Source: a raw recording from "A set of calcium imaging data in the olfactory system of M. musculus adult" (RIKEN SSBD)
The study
The depositors used in vivo two-photon GCaMP imaging in adult mice at several stages of the olfactory system (sensory neuron cell bodies, their axon terminals in olfactory bulb glomeruli, mitral/tufted cells), comparing activity during nasal airflow and during odors.

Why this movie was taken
It is one of a series of repeated trials in one field (anterior2) at airflow rates 50, 100 and 300; this is rate 300 (probably mL/min), trial 4. The labelled structures are olfactory sensory neuron axon terminals in glomeruli; GCaMP (variant not recorded) brightens when calcium rises. Both panels show the same 509 x 509 µm field, 1.99 µm per pixel. Left: fluorescence, gray. Right: dF/F against the mean of 0-9 s: black no change, red +12%, yellow +32%, white +60% or more, blue -10%, cyan -20%. 104 frames, 0.429 s apart, 3-frame running mean, 0.0 to 44.2 s. Stimulus times are not recorded; airflow onset at about 13 s is only inferred from other trials, and its end is unknown. Motion and bleaching are uncorrected; single sniffs are not resolved, and fast flicker or banding may be aliasing. The recording was not selected for content and may be uneventful.

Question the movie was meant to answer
Does calcium in sensory axon terminals change during nasal airflow at this rate, and if so, when and in which glomeruli?

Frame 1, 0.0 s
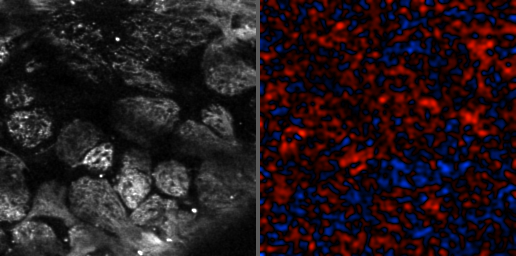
Each rounded compartment here is a glomerulus, where the axons of olfactory sensory neurons expressing the same odorant receptor converge and end. Spikes arriving from the nose open voltage-gated calcium channels in these terminals, and the calcium that enters triggers glutamate release onto mitral, tufted and periglomerular cells. GCaMP reports that presynaptic calcium, which local GABA and dopamine release can also restrain. The terminals fill about a dozen or more glomeruli, roughly 50-130 µm across, with a mottled neuropil. The dark gaps between them are probably unlabelled periglomerular cells and other juxtaglomerular tissue, and the loose fibrous strands at one edge of the field are probably incoming axon bundles of the nerve layer.

The experiment asks whether airflow alone drives these terminals. Other work shows that many sensory neurons respond to mechanical pressure as well as odor, so air could recruit some glomeruli, although trace odor in the stream could do the same.

For now the terminals appear to be at rest: small rises and falls of around 10% are scattered across glomeruli and gaps alike, and none clearly fills one glomerulus, which suggests mostly noise with perhaps slight tissue movement. The brighter glomeruli need not be more active, since resting brightness also depends on GCaMP expression, axon density and focal depth.

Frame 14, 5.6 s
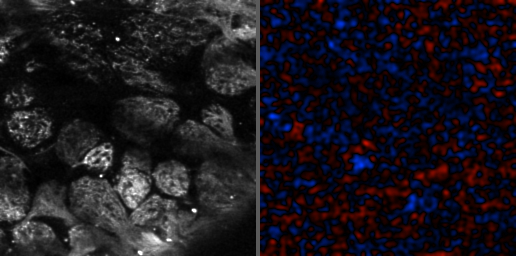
The sensory terminals stay near rest, well before the inferred airflow onset, but one glomerulus drifts in a way that outlasts the flicker. In the small, bright glomerulus tucked against a larger, dimmer one, GCaMP averages about 5% above the baseline mean until about 1.5 s, passes through it near 3.4 s and dips about 3% below at 4.3-4.7 s. By 5.6 s it is back close to baseline, with only part of its interior still low. In hindsight, part of the patchy signal I called noise at 0 s belonged to this glomerulus.

A modest fall in calcium could mean that its axons, which share one receptor, fired less spontaneously or with breathing, or that local inhibition of the terminals rose. A slight focal shift is also possible, especially in such coarse, bright neuropil.

Elsewhere the signal slips from slightly above to slightly below baseline across much of the upper field, gaps included, so bleaching or drift probably explains it better than quieter axons. Terminal calcium is therefore not perfectly flat at rest, and an airflow response must exceed these shifts.

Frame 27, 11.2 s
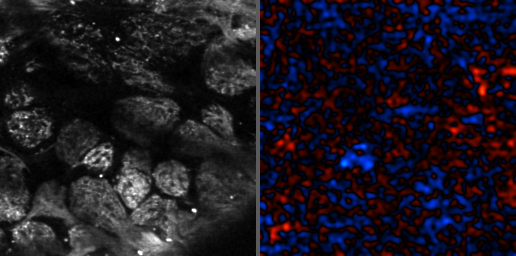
The sensory axons of the small, bright glomerulus lose signal again, and no airflow response is clear yet. Its GCaMP lies within about 1% of baseline at 6.0-7.3 s, then by 8.6 s a dip covers most of this glomerulus and persists, unevenly, at roughly 5-7% below baseline through 11.2 s.

The field as a whole also dims slightly at 8.6-9.4 s, but it largely recovers while this glomerulus stays low, so bleaching or a laser change cannot explain it alone. Because its axons share one receptor, a slow fall in their spontaneous or breathing-driven firing would lower calcium together; stronger presynaptic inhibition could too. A small local focal shift remains possible.

From 10.3 s, patches along the margin of the large glomerulus at the edge of the field rise slightly. They do not fill it, so movement or noise is as likely as calcium entry.

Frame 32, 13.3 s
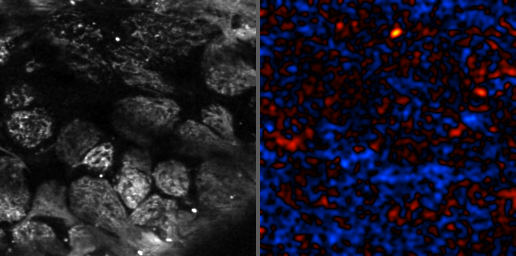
No sensory terminals show a clear airflow response yet, although this interval reaches the inferred onset near 13 s. In the small, bright glomerulus, the axons' GCaMP signal falls furthest at 12.0-12.9 s, roughly 7-9% below baseline, then partly recovers by 13.3 s. The fall began before the inferred onset, so air probably did not cause it; a slow fluctuation in firing or presynaptic inhibition remains possible, as does a local focal shift.

From 12.0 s a weaker dimming of a few percent spreads over much of the lower field, crossing glomeruli and gaps alike, with a nearly straight, horizontal upper limit. Calcium would follow glomerular borders, so slight tissue movement during scanning is likelier.

At 13.3 s a rise lines the lower rim of the round, mottled glomerulus near the opposite edge from the large one, again fitting a small displacement better than calcium entry throughout its terminals. One punctum among the loosely textured axons brightens by about 30%, too small to be a glomerular response.

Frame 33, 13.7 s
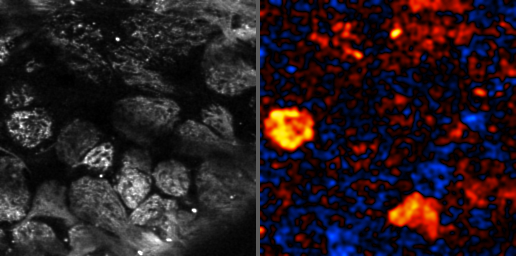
Sensory axons of two separate glomeruli now load with calcium, the first clear response, close to the inferred airflow onset. GCaMP in the round, mottled glomerulus rises to an average of about 25% and fills it to its border, while a wedge-shaped glomerulus in the lower cluster rises about 16%. Most neighbours stay near baseline; the small, bright glomerulus has only come back to it from its earlier dip. Movement or a laser change would not respect glomerular borders this way, so spikes are probably arriving together along axons sharing a receptor and opening presynaptic calcium channels. Airflow pressure could drive these receptor types, as could trace odor; this trial cannot separate them.

The rim of the round glomerulus, which I attributed to displacement at 13.3 s, was more likely the start of this response, as were faint patches in the wedge-shaped one. Averaging across frames blurs the exact onset.

The loosely textured axons rise more weakly and patchily, averaging about 5%, perhaps a diffuse, smaller recruitment.

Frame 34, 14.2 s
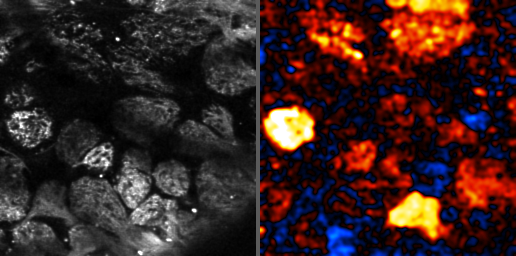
More sensory axons are recruited, and those already responding load further with calcium: GCaMP in the round, mottled glomerulus averages roughly 50%, and the wedge-shaped one about 40%. The loosely textured axons rise about 15% within two separate territories, one with a clear rounded lower border. These are probably two sparsely labelled glomeruli rather than the diffuse recruitment I suggested at 13.7 s. A stronger patch beside them, cut off by the field edge and already near 28%, is probably another.

The small, bright glomerulus reverses its earlier dip to about 12% above baseline, and the broad, dim glomerulus at the margin of the field rises similarly. This graded pattern suggests that receptor types differ in sensitivity to the airflow or to trace odor, although frame averaging makes weaker responses seem later.

The lowest glomerulus deepens to about 9% below baseline, while parts of two other small glomeruli are slightly low. Presynaptic inhibition or reduced firing could explain this, but so could slight displacement.

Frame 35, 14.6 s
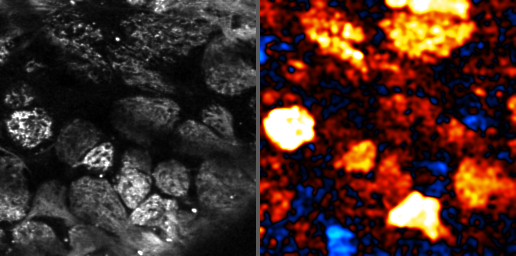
The responding sensory axons are still loading with calcium, and weaker glomeruli are joining them. GCaMP rises to nearly 80% in the round, mottled glomerulus and reaches about 60% in the wedge-shaped one, about 50% in the territory cut off by the field edge and about 28% in the two loosely textured territories. The small, bright glomerulus reaches about 24% and the broad, dim marginal one about 19%. The larger glomerulus touching the small, bright one stays near baseline, so receptor-specific input explains the rise better than a local focal shift. Spikes are probably still arriving faster than the terminals clear calcium, though slow GCaMP kinetics and frame averaging also stretch the rise.

Fainter increases of about 12% now mark the oval glomerulus above the wedge and a triangular one, and about 5% the large central one, perhaps less sensitive receptor types.

Of the low areas, the lowest glomerulus deepens to about 13% below baseline, while the one in the lower cluster shrinks. Neighbour-driven presynaptic inhibition or a drop in resting firing is possible, and displacement remains so.

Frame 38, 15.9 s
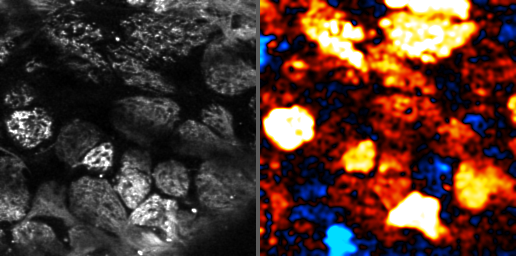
Calcium loading in the recruited axons now levels off. The round, mottled glomerulus peaks near 85% at 15.0-15.4 s and is already slipping, and the wedge-shaped one flattens near 75%. The small, bright glomerulus settles at about 36% and the broad, dim marginal one at about 27%, so calcium entry probably now matches clearance while spikes keep arriving. The two loosely textured territories are still climbing, to nearly 50%; they reached half of their rise about half a second after the round glomerulus, so some receptor types recruit more slowly. Weaker input also spreads: the fibrous strip reaches about 17% and the large central glomerulus about 8%.

Meanwhile, the lowest glomerulus falls to 20% or more below baseline in a compact, sharply bounded patch, and another one cut off by the field edge starts to dim as well. This steady deepening alongside the responses makes true suppression likelier than at 14.6 s. These terminals would need ongoing resting calcium entry to lose, and sensory neurons do fire spontaneously and with nasal air (PMC13116878); their firing could drop, or local GABA or dopamine could inhibit the terminals. A local focal shift remains possible.

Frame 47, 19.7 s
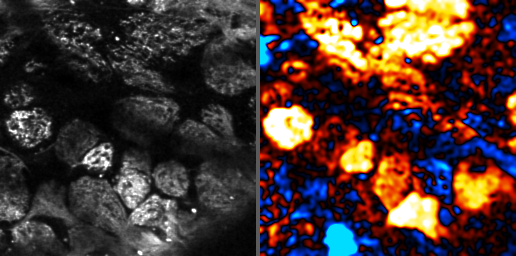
The strongly recruited sensory axons hold high calcium for about six seconds after onset, longer than one brief spike burst would usually leave behind in GCaMP, so spikes are probably still arriving with each breath or with continuing airflow. Receptor types now differ in how well they sustain it. The round glomerulus slips from about 85% to near 63% and the wedge from about 74% to 53%, losses of roughly a quarter that suggest receptor adaptation or presynaptic inhibition, while the two loosely textured territories keep nearly 50% and the small, bright glomerulus holds 35-38% without decline.

Weaker glomeruli diverge too. The oval one above the wedge keeps its rise at 15-18%, whereas the large central one loses most of its gain between 16.3 and 18.0 s. Its upper edge streaks brighter while its lower part and an oblique gap nearby fall below baseline; these paired changes fit a small tissue shift of about 1 µm there, so the central loss cannot be read as axons falling silent.

The lowest glomerulus sinks further to well over 20% below baseline, with its border intact and hardly any sideways movement, and the one cut off by the field edge reaches about 20% below. Sustained suppression is now the better reading for the lowest one, though a focal shift still cannot be excluded.

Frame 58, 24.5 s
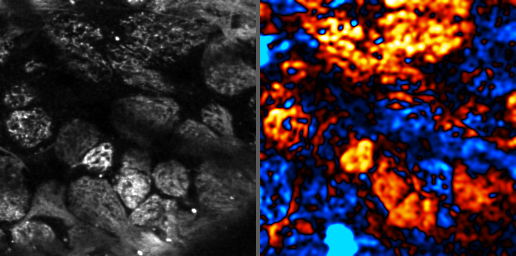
Sensory axons in the recruited glomeruli are now unloading calcium together, probably because their drive has stopped. From 19.7 to 23.6 s the round and wedge-shaped glomeruli sag gradually, to about 42% and 36%. Between 23.6 and 24.5 s the fall turns steep: the round one drops to about 12%, the wedge to 15%, the two loosely textured territories from near 38% to 24%, and the broad, dim marginal one to 7%. The small, bright glomerulus, which had sustained nearly 40% without adapting, falls with them to about 28%, which ties it to the same drive rather than to its slow wander before onset. Adaptation within each receptor type would not be expected to end so abruptly in several glomeruli at once, so airflow or trace odor probably ceased about 10 s after the response began, leaving pumps and exchangers to clear the terminals.

Several weakly recruited glomeruli step down by 3-5% in the same second, too little to explain the main drop; they may lose a small input too, or share a tissue shift.

The lowest glomerulus stays far below baseline, at its deepest from about 21 s. Suppression tied to the response might lift soon, whereas a persistent deficit would favour a focal shift.

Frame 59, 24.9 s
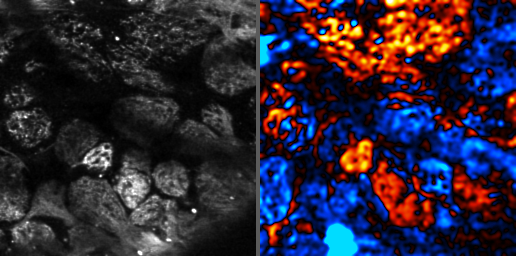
The sensory axon terminals keep clearing calcium. The round, mottled glomerulus is already back at baseline on average, with patches above and below it. The wedge-shaped one and the oval one above it reach about 7%, and the broad, dim marginal one about 2%. The two loosely textured territories, which responded less strongly than the round one, still hold roughly 15%, and the small, bright glomerulus about 20%, half of what it held at 23.6 s. One shared indicator decay would not reverse that ranking, so input or calcium clearance probably ends a little later in some receptor types, although a downward baseline step could exaggerate it.

Such a step is visible: the large central glomerulus, the small, round one in the lower cluster and others that barely responded lie about 5-8% below baseline, several having lost that much since 23.6 s. This is too fast for bleaching and coincides with the end of the response, so it is either the loss of a weak airflow-driven input to many glomeruli or a small shared tissue shift. The lowest glomerulus remains far below baseline, but it is too soon to tell suppression from a focal shift.

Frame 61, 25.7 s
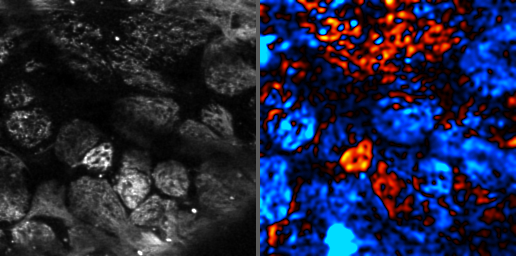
The sensory terminals of the round, mottled glomerulus have cleared their response and now undershoot, averaging about 6% below baseline at 25.3 s and 10% by 25.7 s. After strong drive, these axons may fire less than at rest because of receptor adaptation, or presynaptic inhibition may outlast the input. However, the large central glomerulus and the large marginal one, neither strongly recruited, sit about 8% low too. This shared part arrived within about two seconds of the end of the response, so gradual bleaching cannot explain it; many axon types may briefly lose resting or breathing-driven input, or the tissue may have shifted slightly.

The wedge-shaped and broad marginal glomeruli fade to within a few percent of baseline, the oval one keeps about 2%, and the two loosely textured territories fall to about 5%, fitting slower unloading rather than steady lingering input. The small, bright glomerulus stops falling at about 15-17%, having lost more than half of its response along with the others; slowly ending input, independent activity or a local focal shift could hold the rest.

The lowest glomerulus, deeply dim until now, begins to brighten by 25.7 s, about a second after the others fell. Recovery this soon after the drive ends supports suppression linked to the response.

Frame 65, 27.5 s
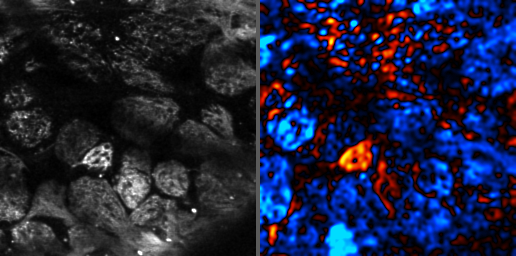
The axons in the two loosely textured territories finish unloading. GCaMP there falls from about 5% to baseline by 26.6 s and then shows only scattered puncta above and below it, as expected if pumps and exchangers clear the last calcium without new spikes. This supports slow clearance over lingering input.

The lowest glomerulus recovers strongly meanwhile: its deficit shrinks from over 30% to about 20% by 27.5 s, while its neighbours stay put. Wearing-off presynaptic inhibition or returning spontaneous firing would restore resting calcium over seconds like this.

The round, mottled glomerulus stays about 11% below baseline, while the large central one recovers to within about 5%. The central one is also sliding back after its earlier displacement, so the contrast does not prove a true after-response undershoot, though adaptation-reduced firing or lasting presynaptic inhibition remains plausible.

The oval glomerulus averages baseline, with a rise left only as a strip along one side, which is probably displacement. The small, bright glomerulus holds about 15-18%.

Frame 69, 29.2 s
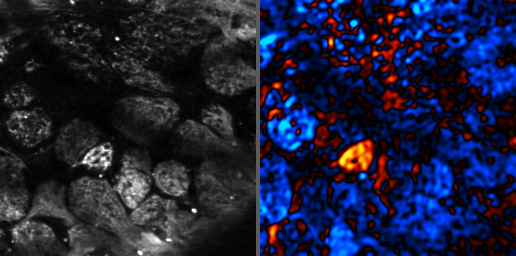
The lowest glomerulus keeps recovering: its deficit shrinks from about 20% at 27.5 s to about 11% by 29.2 s, continuing the brightening that began as the other glomeruli cleared. Its dimming and its recovery both take seconds, slower than the rise and fall of the responders. Lingering presynaptic inhibition or reduced spontaneous firing that eases gradually fits this, and bleaching cannot; tissue settling back into focus could look the same.

The undershoot in the round, mottled glomerulus is only marginally shallower, at about 10%. The small, round glomerulus in the lower cluster does not recover but sinks to about 8% low, so some residual drift remains.

The small, bright glomerulus edges up slightly, from about 18% to 21%. Slow calcium clearance cannot explain a rise, so a slow change in firing or a local focal shift is riding on whatever remains of its response.

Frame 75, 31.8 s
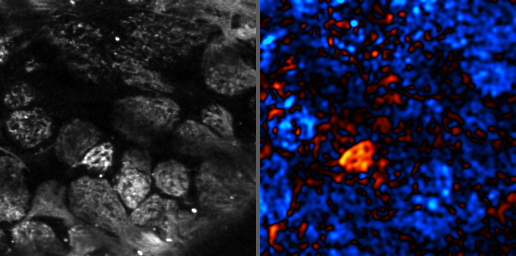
The sensory axons of the lowest glomerulus keep recovering: the deficit of about 11% at 29.2 s fades to about 7% by 31.8 s, and the patch barely stands out from its surroundings. The deficit therefore deepened during the airflow response and lifted over several seconds after it ended. That fits presynaptic inhibition wearing off or spontaneous firing resuming, although tissue settling back into focus is still possible.

The undershoot in the round, mottled glomerulus also eases, from about 8% at 29.6 s to a patchy 6% by 31.8 s, as its axons probably return toward resting activity. The large marginal glomerulus instead dips again to about 8% low, and the small, round one in the lower cluster stays about 7% low, so drift probably contributes there.

The small, bright glomerulus slips from about 21% to 18%. This slow wander resembles its fluctuation before onset, so a changing firing rate or focal shift fits better than delayed clearance.

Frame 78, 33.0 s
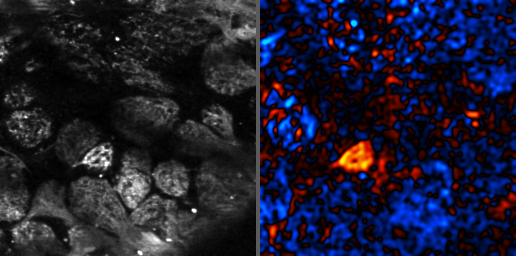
The sensory terminals are mostly near rest, with no new glomerulus-wide response. The small, bright glomerulus reverses its slip at 31.8 s: GCaMP climbs back to about 20%, and from 32.6 s the rise reaches into its tapered corner, where axons probably enter or leave the neuropil. Renewed firing could do this, as could a slight focal shift bringing that corner into view.

The lowest glomerulus comes within about 4% of baseline, so its recovery is nearly complete. The large marginal glomerulus halves its roughly 8% deficit, leaving a patch at its outer side, so its dip at 31.8 s was not a one-way bleaching loss. The small, round glomerulus in the lower cluster keeps its deficit mainly as an arc along its upper and outer rim, which fits displacement better than suppression, while a weak dimming below it crosses neighbouring borders.

The round, mottled glomerulus stays patchily low, by about 4-5%. Two puncta in a small glomerulus near the large marginal one brighten to about 25% from 32.2 s, too local to be a shared response.

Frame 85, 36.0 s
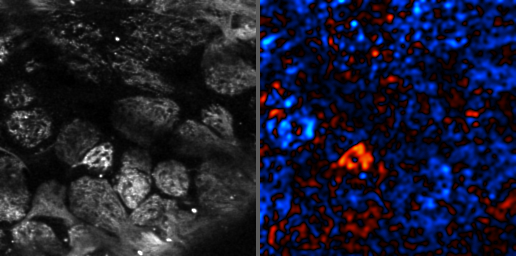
The axons of the small, bright glomerulus lose signal again, while the other sensory terminals stay near rest with no new glomerulus-wide response. GCaMP there slides from about 19% at 33.5 s to roughly 12% by 36.0 s, and the rise withdraws from the tapered corner. An interior spot returns to baseline first, leaving a ring of raised signal. Slowing firing could lower calcium like this, but the uneven loss across axons that share one receptor adds weight to a focal shift in this coarse neuropil.

The lowest glomerulus is back at baseline by about 35.2 s, so its axons have fully regained their resting signal.

The round, mottled glomerulus remains about 5% low, most strongly along its inner rim, so displacement now probably contributes more to its lasting undershoot than adaptation or presynaptic inhibition alone.

The dimming in the lower cluster fades, with the small, round glomerulus keeping a weakening outer arc. From 35.2 s a faint rise appears near the bottom of the field, crossing glomerular borders, which suggests movement rather than input. The two puncta near the large marginal glomerulus fade to about 15%.

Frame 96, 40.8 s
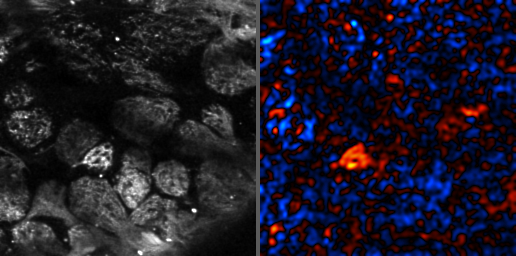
The sensory terminals stay near rest, with no new glomerulus-wide response this long after the airflow response ended. The round, mottled glomerulus averages about 4% low at 39.9 s and 2% low by 40.8 s, a mix of patches above and below baseline. Its axons are probably regaining resting calcium, although tissue settling could look similar.

In the small glomerulus near the large marginal one, the two puncta that had faded return as a short streak, reaching about 33% at 38.6 s before easing to 20-25%. A few axons could be loading calcium, but a spot at the margin of the large marginal glomerulus rises and fades with it, and a thin dim strip lies beneath, so shared displacement is likelier.

At 40.8 s the adjoining triangular glomerulus shows a faint, patchy rise of a few percent, too brief so far to call renewed input. The small, bright glomerulus wanders between about 9% and 14%, and its interior spot refills, with no tie to the airflow response in these small swings.

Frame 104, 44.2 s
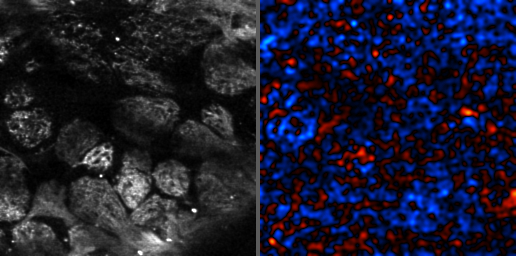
The small, bright glomerulus loses its remaining signal, while no other glomerulus shows a new response before the recording ends. Its GCaMP falls from about 12% at 41.2 s to within a few percent of baseline by 43.8-44.2 s, with a strip along its lower rim below baseline. Slowing firing could lower calcium in these axons, but paired gains and losses across one glomerulus favour a shift in focus or position for this last step, especially as faint horizontal bands cross the lower field at the same time.

The round, mottled glomerulus is again about 5% low from 42.5 s, so the resting calcium I thought its axons were regaining at 40.8 s was not a lasting recovery. The upper field dims slightly too, so drift or bleaching probably contributes. The triangular glomerulus loses its faint rise, confirming no renewed input. The streak of puncta near the large marginal glomerulus flares once more, to about 44% near 42.0 s, still with a dim strip beneath it, and stays local.

Overall, the strongest evidence for airflow-linked calcium entry remains the border-filling rise at about 13.7 s and the shared decline near 24.5 s.

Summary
Axons of sensory neurons sharing a receptor converge on one glomerulus, where spikes open presynaptic calcium channels and drive glutamate release. Until about 13.3 s the terminals stayed near rest, apart from a drift of a few percent in the small, bright glomerulus. From about 13.7 s, calcium rose within glomerular borders, peaking near 85% in the round, mottled glomerulus, about 75-80% in the wedge-shaped one and a territory cut off by the field edge, 50% in two loosely textured territories, 36% in the small, bright one and 27% in a broad marginal one. Many others changed little.

The response lasted about ten seconds, so spikes probably kept arriving. The round and wedge-shaped glomeruli declined to roughly half of their peak, while the small, bright one held. All responders fell steeply together between 23.6 and 25.3 s, probably when the drive stopped. The lowest glomerulus did the opposite: it dimmed by well over 20% during the response, began to brighten about when the others cleared, near 25 s, and reached baseline by about 35 s. Afterwards no new glomerulus-wide response appeared.

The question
The movie answers this well for timing and place. Calcium in sensory terminals rises, selectively, from about 13.7 s until the shared fall near 24.5 s. The frames at 14.2 and 15.9 s show which glomeruli respond. Filling to glomerular borders, a shared time course and almost no tissue movement at onset make movement or bleaching unlikely causes. The three other trials at this rate show the same glomeruli rising and falling at nearly the same times, though the wedge-shaped and loosely textured ones vary in size; in one trial at rate 50 the round glomerulus rises only briefly.

The link to airflow still rests on an inferred onset. Without recorded stimulus times, pressure cannot be separated from trace odor or altered breathing, and one slower trial only hints at rate dependence. Dips of a few percent in other glomeruli just after the response are uncertain because motion is uncorrected.

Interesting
1. The lowest glomerulus dimmed with its border intact, and the same dimming and recovery occurred in all three repeats and, more weakly, at rate 50. Sensory neurons fire spontaneously and with nasal air (PMC13116878), so there is resting calcium to lose. Reduced firing, for instance if the stream dilutes an ambient odor, or presynaptic inhibition by GABA or dopamine could do it. Confidence in suppression is now fairly high, since sideways movement was under 1 µm; a repeatable focal shift is not excluded. Use a calcium-insensitive reference, then block GABA-B and D2 receptors.

2. Receptor types sustained the response differently: by 23 s the round and wedge-shaped glomeruli had fallen to about 55% of peak, while the small, bright one had not declined. Repeats agree for the wedge and the small, bright one. Receptor adaptation or presynaptic inhibition could differ between them. I am fairly confident of the difference, not its cause. Compare with brief nerve stimulation.

3. The small, bright glomerulus lost more than half of its response with the others but kept about 15-20%, fading slowly until 44.2 s. All three repeats show a similar tail, so input that outlasts the airflow is plausible, but uneven gains and losses suggest some focal shift. Confidence in a neural tail is moderate. Record longer, with volumetric imaging and breathing.

